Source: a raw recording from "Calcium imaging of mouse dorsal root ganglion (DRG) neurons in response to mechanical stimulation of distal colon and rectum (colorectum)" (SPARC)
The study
The authors keep mouse DRGs connected to the distal colon and rectum ex vivo, stimulate the gut mechanically (distension, mucosal shear) and then chemically, and image which sensory neurons respond and where they lie.

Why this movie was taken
It is one of many recordings made to survey colorectal neurons across ganglia and stimuli; it was not chosen for its content and may be uneventful. It shows the S1 DRG of a male mouse, 23.8 weeks, saline group. The file name indicates mucosal shear (fluid flow along the colorectal lining); onset times are not recorded. VGLUT2 sensory neurons express GCaMP6f (brighter when calcium rises); only a small share of them serve the colon. Top: widefield fluorescence, reduced in size. Bottom: same field, aligned, showing each spot's rise over its baseline relative to its surroundings (black none, white 4%), lightly smoothed. This panel hides field-wide changes; movement, focus shifts or debris can light it up, and rings or crescents are probably dust. 175 frames, 0 to 34.8 s, one kept in 12, so brief events can be missed. Scale not recorded.

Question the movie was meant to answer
Do any neurons in this ganglion change their calcium signal during mucosal shear, and if so which, where and when?

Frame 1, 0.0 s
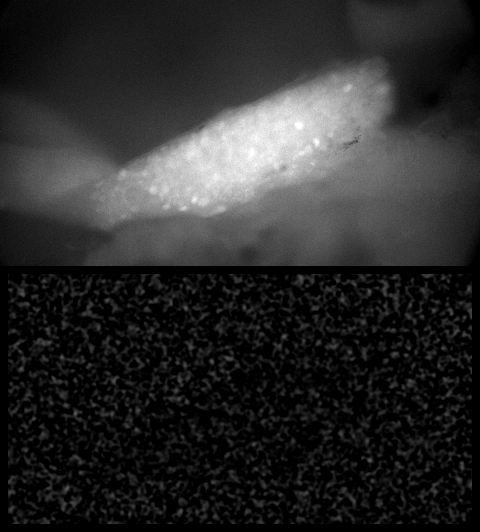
The S1 ganglion houses the cell bodies of sensory neurons, each sending one axon branch to the periphery and another to the spinal cord. A few of these neurons serve the distal colon and rectum. When flow drags on the mucosa, mechanically gated channels in their endings, probably including Piezo2, or signals from neighbouring epithelial cells can trigger spikes. Spikes that reach the soma open voltage-gated calcium channels, and the calcium that enters brightens GCaMP6f over tens to hundreds of milliseconds, fading over about a second. Mucosal shear therefore asks which somata receive traffic from the gut lining.

At the start the ganglion appears to be at rest. Packed, rounded VGLUT2 neurons fill its elongated body, which narrows at one end toward what is probably a nerve or root. A minority of somata, many along one flank, stand out from their neighbours. That static brightness could reflect more GCaMP6f, higher resting calcium or a shallower position, and does not by itself mean firing. The relative-change map shows only fine speckle, as strong outside the ganglion as within it, so no neuron is detectably above baseline. Whether shear has begun cannot be told, and weak or deep responses could be lost in out-of-focus glow.

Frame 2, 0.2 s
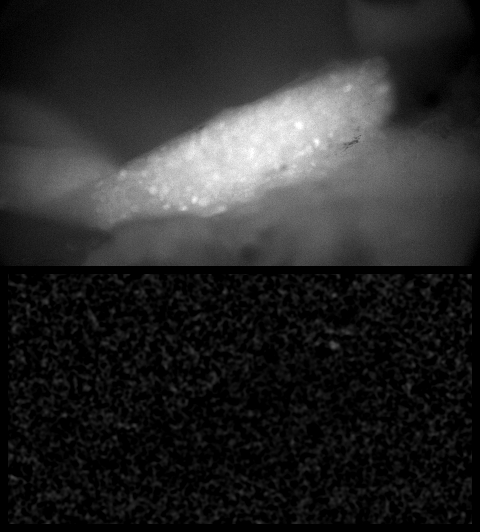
The ganglion still looks essentially at rest, with no soma clearly joining a response in this first fifth of a second. The strongly fluorescent neurons keep their brightness, which fits stable differences in GCaMP6f content, resting calcium or depth rather than firing.

One small spot in the relative-change map now stands slightly above the speckle, inside the ganglion near its margin at the blunt end, with a faint streak beside it. A neuron there could be starting a small calcium rise, since one or a few spikes would lift GCaMP6f by only a small amount in a soma under out-of-focus glow. However, a streak does not follow the outline of a cell. The ganglion itself has not measurably moved, so local flicker in loose surface tissue, or an optical effect, is more likely than the whole ganglion shifting. A real calcium transient should persist or grow and then fade in place as a rounded patch. Until then, this is a candidate and not evidence of mucosal shear input.

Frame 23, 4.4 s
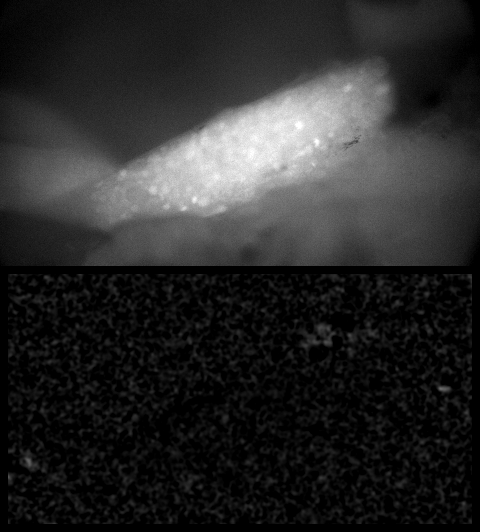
One neuron deep in the blunt end has probably fired twice, weakly, while the rest of the ganglion stays quiet. Its GCaMP6f signal jumps about 2% above its surroundings at 0.8 s and again, in the same rounded spot, at 2.2–2.4 s. Each rise is complete within about 0.2 s and is mostly gone within a second. That fast rise and slower fade suit one or a few spikes opening somatic calcium channels, with pumps and buffers then clearing the calcium. In ganglia prepared this way, GCaMP6f can resolve single action potentials at low rates [PMC6513768]. Whether the spikes come from the gut or arise spontaneously cannot be told.

The signal nearer the margin behaves differently. It waxes and wanes as a thin, shifting streak, then becomes a ragged smear beside a darkened patch, which no soma would do. The ganglion itself holds still throughout, so it is not sliding or rocking; loose surface tissue or moving fluid above it are guesses. Patches just as strong appear outside the ganglion, where there are no somata. The brightest neurons hold steady.

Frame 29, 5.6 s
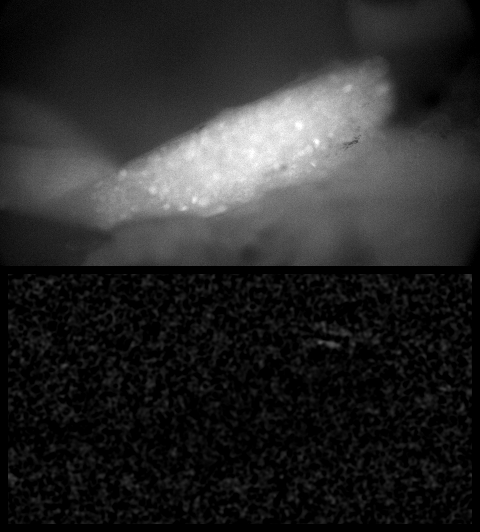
The deep blunt-end neuron has probably fired again, its third small calcium rise. Its GCaMP6f spot jumps by about 2% at 4.6 s, stays up at 4.8 s and fades over roughly half a second, in exactly the place where it brightened at 0.8 and 2.2–2.4 s. Repeated rises of similar size and shape, about 1.5 to 2.5 s apart, suggest low-rate firing, perhaps one or a few spikes each time. A soma drifting through focus would have no reason to repeat a fast rise and slower fade. Ongoing activity in the nerve or soma could produce this without shear.

This rise coincides with the ragged smear at the blunt-end margin, which is strongest at 4.6–4.8 s and thins into nearly parallel streaks by 5.2–5.6 s. The earlier rises came without such a smear, so the coincidence is probably chance. The smear changes shape while the ganglion holds its position, so it reports neither a firing soma nor the whole ganglion moving. Patches outside the ganglion fade over the same second. The brightest somata stay steady.

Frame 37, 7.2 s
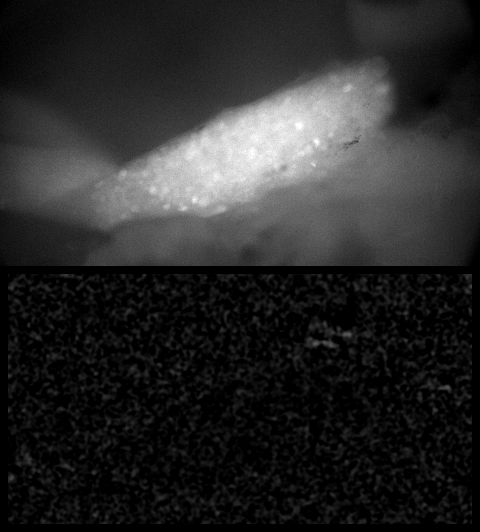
The ganglion gives no convincing sign of mucosal shear input, and the deep blunt-end neuron is quiet over this interval. Its silence fits low-rate, irregular firing.

The streaks along the blunt-end margin fade through 5.8 s, are nearly lost in speckle at 6.2 s, reappear as a thin arc at 6.4 s, then return as paired streaks by 7.0–7.2 s. A firing soma would not change from streak to arc and back. The body of the ganglion stays where it was, so this is not the ganglion rocking; a stationary optical fault, loose tissue or fluid over the margin would be needed, and the movie does not say which.

One small, rounded spot inside the ganglion, near the flank toward the narrow end, holds its place from 6.2 to 6.6 s and is gone by 7.0 s. That duration would suit a neuron firing a spike or two, but the spot barely exceeds the speckle, and similar patches appear outside the ganglion over the same period. It remains a weak candidate. The brightest somata stay steady.

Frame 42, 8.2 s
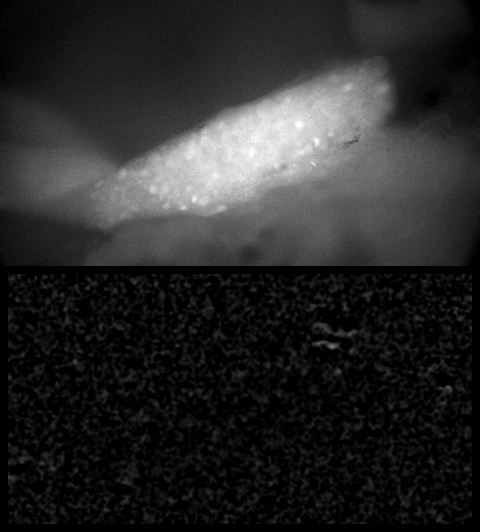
The whole ganglion is pulled abruptly to a new position, the clearest mechanical event so far. It dips slightly, then shifts between about 7.6 and 8.2 s by roughly a tenth of a soma's width, with blunt end, narrow end and surface debris moving together. Something pulling on the attached nerve or bath would do this. The onset of flow through the colorectum is a plausible cause, because another shear recording of this ganglion shows a similar jump, but onset was not recorded and a gut contraction remains possible.

At 8.2 s the deep blunt-end neuron brightens again in its usual place, by a little under 2%. Its size and shape match its earlier rises, which came while the ganglion was still, so another spike or two fits best, although this one follows the shift so closely that motion may contribute. The neuron was already firing before the shift, so this rise is not evidence of a response to shear. The margin streaks return as two sharper, wavy lines by 8.0–8.2 s. The brightest somata show no rise.

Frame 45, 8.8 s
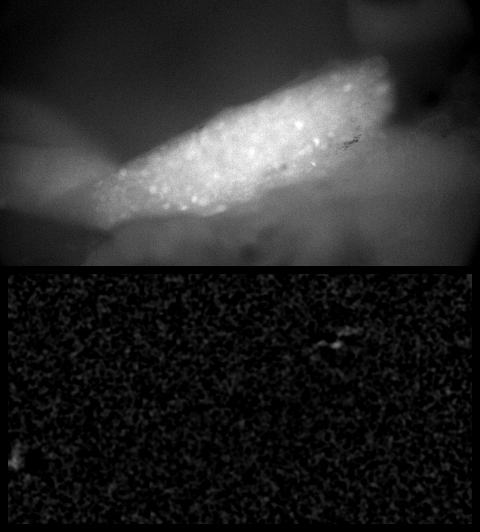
The deep blunt-end neuron clears its small calcium load while the ganglion settles in its new position. Its spot is already fainter at 8.4 s and near speckle by 8.8 s. This fade over about half a second is the one it showed after earlier rises, and fits pumps and buffers clearing the calcium from one or a few spikes. The ganglion no longer moves during the fade, so a soma rocking through focus is less likely.

The margin's two wavy lines shorten and break up, leaving a small, brighter knot on the inner line at 8.8 s. It shows no rise and fall of its own, so nothing yet marks it as a neuron.

The strongest new signal lies outside the ganglion, in the out-of-focus tissue beyond its narrow end, probably the nerve or root. It appears by 8.6 s, within a second of the shift, and grows by 8.8 s. Axons there could carry GCaMP6f, but a broad, ragged patch more likely shows tissue displaced by the same pull. The brightest somata hold steady.

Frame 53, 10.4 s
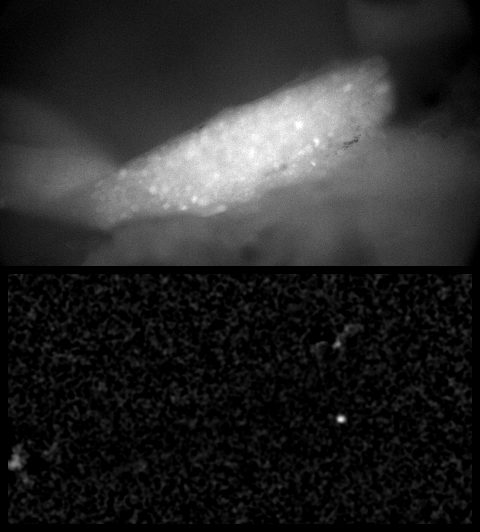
A single neuron on the flank toward the blunt end, just beside the dark surface debris, begins a real calcium response, the strongest so far. Its GCaMP6f signal first lifts at 9.0 s, about a second after the ganglion was pulled, steps up again by 9.8 s and reaches about 6% above its surroundings at 10.4 s, when the soma becomes visible as a faint rounded disc in the fluorescence itself. One spike would lift GCaMP6f quickly and then let it fade, so this stepwise climb over more than a second suggests repeated spikes adding calcium faster than the soma clears it. The debris keeps its place on the ganglion and no darkened partner appears, so uncovering is unlikely. The same soma also brightens in other recordings of this ganglion, as expected of an active neuron. If the pull marks flow starting, the input probably comes from the gut; spontaneous firing is not excluded.

The blunt-end knot also persists, but its attached streaks bend into arcs, unlike a soma. Beyond the narrow end, the bright patch borders a darkened one, supporting tissue displacement. The other bright somata remain steady, so any recruitment is sparse.

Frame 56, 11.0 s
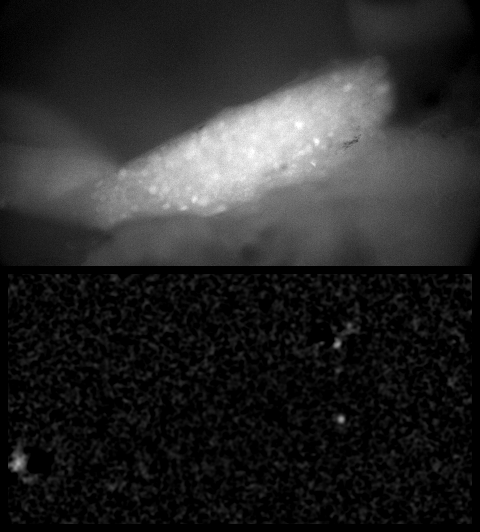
The neuron on the flank beside the surface debris has stopped building calcium and is clearing it. Its spot stays near its peak through 10.6 s, then dims in place at 10.8 and 11.0 s, to a little over half its peak, while remaining rounded and soma-sized. A stepwise climb of about a second followed by this slower fade suits a burst that has slowed or ended, with pumps and buffers lowering calcium and GCaMP6f releasing it. The ganglion holds its position, which argues against a focus shift. A link to shear is still unproven.

Deeper in the blunt end, the neuron that flickered earlier fires weakly again: its spot appears at 10.6 s, is clearest near 10.8 s and is fainter by 11.0 s. Its rise comes while the flank neuron is fading, so the two run on separate inputs.

The blunt-end knot sharpens by 11.0 s as its flanking arcs weaken, but a darkened area sits beside it and it shows no transient of its own, so a surface or optical effect fits better than a neuron. Beyond the narrow end, the growing dark patch beside the bright one again indicates displacement.

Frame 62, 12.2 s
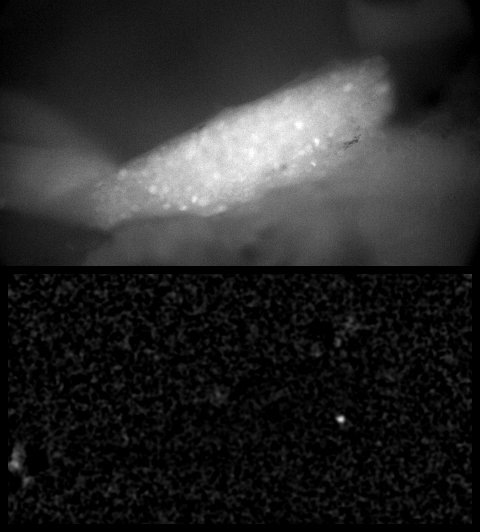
The neuron on the flank beside the surface debris fires a second burst, which raises its calcium again before the first rise has fully cleared. Its GCaMP6f signal falls to about 2% near 11.6–11.8 s, then jumps to about 5% at 12.0 s and is still near that level at 12.2 s, compact and in the same place. This second peak is slightly lower than the first despite the calcium left over, so it probably reflects fewer or less closely spaced spikes. The rise is complete within about 0.2 s, faster than the first, as expected of a tight group of spikes. Meanwhile, the blunt-end and narrow-end signals weaken and the ganglion and debris hold still, which strengthens the calcium reading. Repeated bursts could come from ongoing shear or spontaneous firing.

The blunt-end knot is strongest around 11.2–11.4 s, then fades to near speckle by 12.2 s beside a persistent dark area. It changes slowly and irregularly rather than as a fast rise and fade, so a neuron there is unlikely. No other soma clearly joins.

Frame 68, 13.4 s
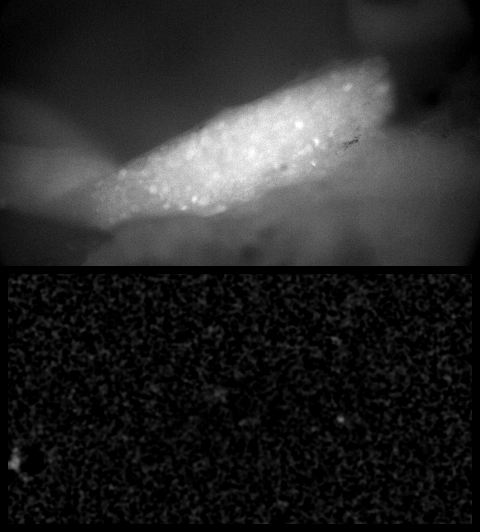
The neuron on the flank beside the surface debris is clearing the calcium from its second rise. Its GCaMP6f spot, strongest around 12.0–12.2 s, dims in place to about half by 13.4 s while staying rounded, with no third rise. A decline lasting over a second fits firing that has slowed or stopped while pumps and buffers lower calcium. Two rises with similar slow fades, while the ganglion stays still, make bursts far more likely than a change of position. Their cause, ongoing shear or spontaneous activity, remains unknown.

The blunt-end knot returns weakly around 12.4–12.8 s and then sinks back toward speckle, without the fast rise of a calcium transient. A faint, diffuse patch inside the mid-ganglion, toward the opposite flank, persists throughout. A deeper neuron blurred by overlying tissue could produce it, but it shows no clear rise and fall. Beyond the narrow end, the paired bright and dark patches remain, which still suggests displacement. No further soma convincingly joins.

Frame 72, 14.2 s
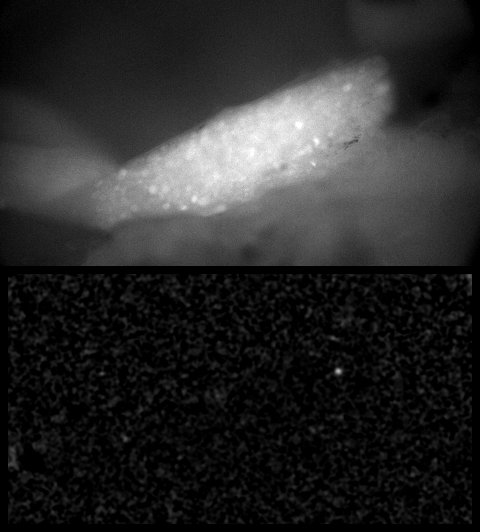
The deep blunt-end neuron fires its strongest response so far, and a neuron in the mid-ganglion probably joins weakly. The deep cell's GCaMP6f signal steps up at 13.6 s, jumps again at 14.0 s to more than 3% above its surroundings and is a compact, rounded spot through 14.2 s. The two steps fit at least two groups of spikes whose calcium adds up in one soma. It lies exactly where the weaker rises of about 2% appeared before, so this is the same cell firing more than usual rather than a new recruit. The ganglion is still and the spot has no darkened partner.

A mid-ganglion spot jumps by nearly 2% at 13.6 s, stays up at 13.8 s and fades quickly, as one or a few spikes would. It is a weaker candidate. The neuron beside the debris has nearly cleared its calcium by 14.0 s. The cells peak at different times, which argues against one shared jolt but does not tie any of them to shear. A faint spot near the narrow end at 14.0–14.2 s stays barely above speckle.

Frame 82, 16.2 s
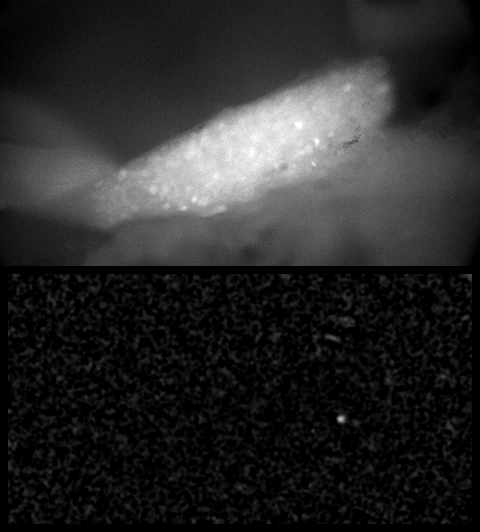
The neuron beside the surface debris fires again, giving two more calcium rises in the same soma. Its GCaMP6f signal is only a hint at 14.2–14.8 s, reaches about 3% by 15.2 s, sags to about 2% by 16.0 s and jumps to nearly 5% at 16.2 s. Recurring bursts separated by brief lulls fit a sustained or fluctuating drive, whether shear or intrinsic activity. The debris stays fixed to the ganglion, so it does not explain rises of this size. The margin streaks return at 16.2 s but follow a different course from this cell.

The deep blunt-end neuron clears its calcium over about a second, dimming in place to a trace by 15.2 s, which supports a short burst. In the mid-ganglion, the spot seen at 13.6 s rises again at 14.6 s, in the same place and by about 2%, then fades by about 15.6 s, so one neuron there has probably fired twice. A separate, weaker spot nearer the opposite flank is clearest at 15.0 s and quickly lost; it remains a single, weak candidate. The spot near the narrow end did not persist.

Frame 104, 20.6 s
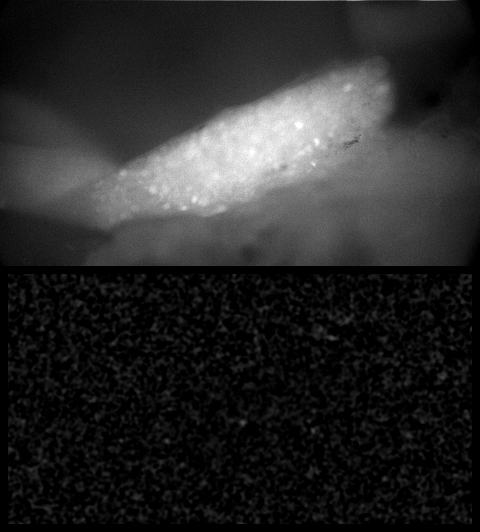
The neuron beside the surface debris ends its run of bursts and falls quiet, so whatever drove it has probably stopped or dropped below the level needed to fire it. Its GCaMP6f signal is still about 3% at 17.0 s, a trace by 17.6–18.0 s and does not visibly return by 20.6 s. The fade has the same one-second pace as after its earlier bursts, as expected if pumps and buffers clear the same soma each time. Over about 15.5–18 s the ganglion creeps part of the way back toward its original position, so the pull on it may also be easing, although the two need not be linked.

Other neurons carry on. The deep blunt-end cell gives one more small rise of under 2% at 18.4 s that is gone by about 19 s. The mid-ganglion neuron rises weakly near 17.4 and 19.2–19.4 s and more clearly, by nearly 2%, at 20.4 s, each time in its usual place and for well under a second. Silence in one cell while others fire fits separate inputs rather than a loss of focus. Adaptation of the flank cell's endings is possible but not shown.

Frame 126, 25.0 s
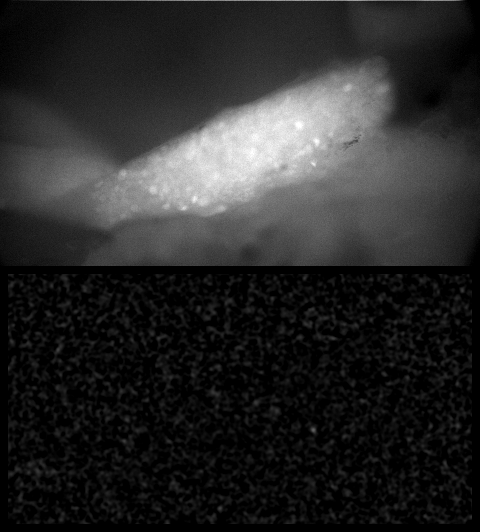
The ganglion is mostly quiet over these four seconds, with no burst in the flank neuron and no further rise in the deep blunt-end one. Any drive to visible neurons is now weak or absent. The mid-ganglion neuron finishes its rise of 20.4 s and is gone by about 21 s, as a soma clearing a few spikes' worth of calcium would. A trace returns there near 24.2 s, too weak to count.

A small, sharp, bright object on the flank toward the blunt end gives a faint, repeatedly flickering signal, at 20.6, 22.0 and 24.2 s and slightly stronger at 25.0 s. It is unlikely to be a responding soma. It is wedge-shaped, about half as wide as the neurons that fired, and lies several soma widths from the flank neuron that burst. Its signal comes from a slow brightening that began near 3 s and levelled off around 14 s, far slower than a calcium transient. A particle or cell fragment settling into focus would fit. The faint patch in the mid-ganglion shows no clear rise and fall, and the blunt-end margin signal fades after 22.8 s.

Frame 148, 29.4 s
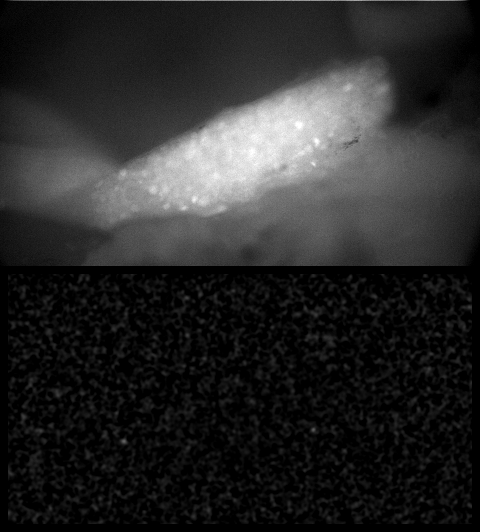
The flank neuron beside the surface debris probably fires once more, briefly, after more than eight seconds of quiet. Its GCaMP6f signal lifts at 26.2 s, peaks near 2% at 26.4 s and is gone by 27.0 s, in the same place as its earlier bursts, with a possible weaker flicker at 27.6 s. A rise a third as large as the first burst fits only a few spikes. The ganglion does not shift at that moment. Whatever drives this cell, whether shear or its own excitability, therefore still reaches threshold now and then.

A soma at the narrow end that was already one of the brighter cells stands slightly above speckle by 29.4 s. Its change is about 1% at most, slow and irregular, without a fast rise or a one-second fade, so a slight drift in focus fits better than firing. The small, sharp object on the flank stays raised and is clearest around 27.2 s, but still shows no transient. The blunt-end margin flickers again at 25.8 and 28.0 s while the ganglion holds its position, and the tissue beyond the narrow end also waxes and wanes.

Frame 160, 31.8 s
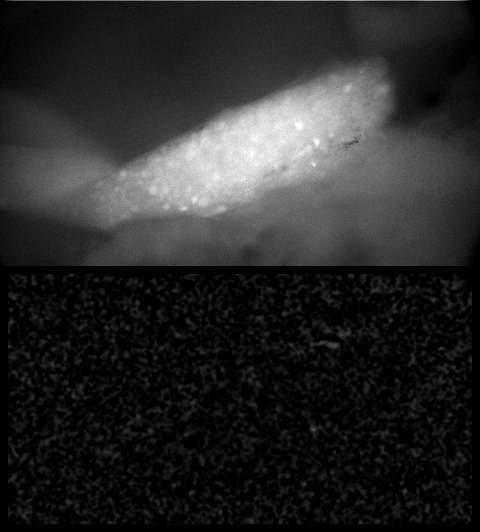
The ganglion snaps back close to its original position, moving as one piece between about 29.4 and 29.8 s. This reverses the pull of 7.6–8.2 s almost 22 s later, so something applied a steady force in between and then released it. Flow being switched on and off is the likeliest cause: another shear recording of this ganglion shows the same pull and release, also about 22 s apart. The stimulus was not logged, so this remains an inference.

No neuron answers the release. The flank, deep blunt-end and mid-ganglion cells that fired earlier all stay at baseline, which fits endings losing their drive, although all three were already mostly quiet. The paired streaks at the blunt-end margin reappear and are strongest at 31.0 s. They were also prominent before the pull, so their return follows the ganglion's position and not firing.

The narrow-end soma keeps its faint signal to about 31.2 s and loses it by 31.6 s, without a burst. The small, sharp object on the flank stays slightly raised with no distinct rise and fall.

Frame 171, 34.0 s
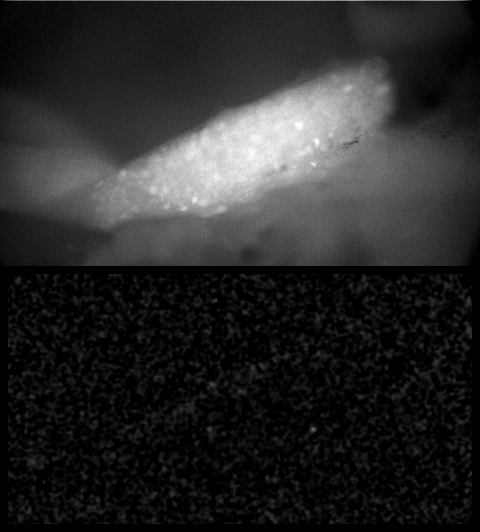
The ganglion is quiet and stationary over these two seconds. The flank, deep blunt-end and mid-ganglion neurons that fired earlier show no new calcium rise, which fits a ganglion no longer receiving much drive, though so short a silence proves little.

The small, sharp object on the flank keeps its slightly raised signal. It is weak at 31.8–32.2 s, clearer at 32.6–32.8 s, slightly weaker by 33.6 s and clear again at 34.0 s. These swings are small, irregular and lack the fast rise and one-second fade of the earlier bursts, so they reflect a tiny bright object flickering and not a neuron spiking.

The blunt-end streaks also come and go, but the ganglion does not rock with them: it holds the position it returned to at about 29.6 s. Loose tissue, fluid or an optical fault over the margin would fit. A tiny spot toward the opposite flank of the mid-ganglion reaches about 1% at 34.0 s, where one appeared at 15.0 s. A neuron firing a spike there is possible but unproven. No neuron shows a convincing shear response.

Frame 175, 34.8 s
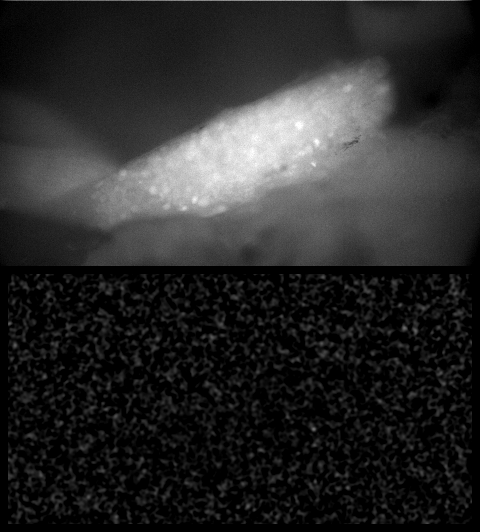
The recording ends with no neuron starting a new calcium response. The tiny spot in the mid-ganglion fades, and the small, sharp object on the flank flickers slightly without a transient. The ganglion stays where it settled after about 29.6 s. The stronger speckle at 34.8 s covers tissue and background alike, so it is noise and not recruitment.

Over the whole movie, the best evidence for activity is the run of bursts in the flank neuron beside the debris, peaking near 10.4, 12.0, 15.2 and 16.2 s, with a brief return at 26.4 s. A neuron deep in the blunt end fires weakly and repeatedly from 0.8 to 18.4 s, most strongly at 14.0 s. A mid-ganglion neuron probably fires several times, most clearly at 13.6, 14.6 and 20.4 s. The flank bursts begin about a second after the ganglion is pulled at 7.6–8.2 s, and no clear rise in these three cells follows its release at 29.4–29.8 s. That order fits shear input to the flank cell, whereas the deep cell was active beforehand and needs no stimulus. With the onset unrecorded, gut input remains probable for one neuron and unproven for the others.

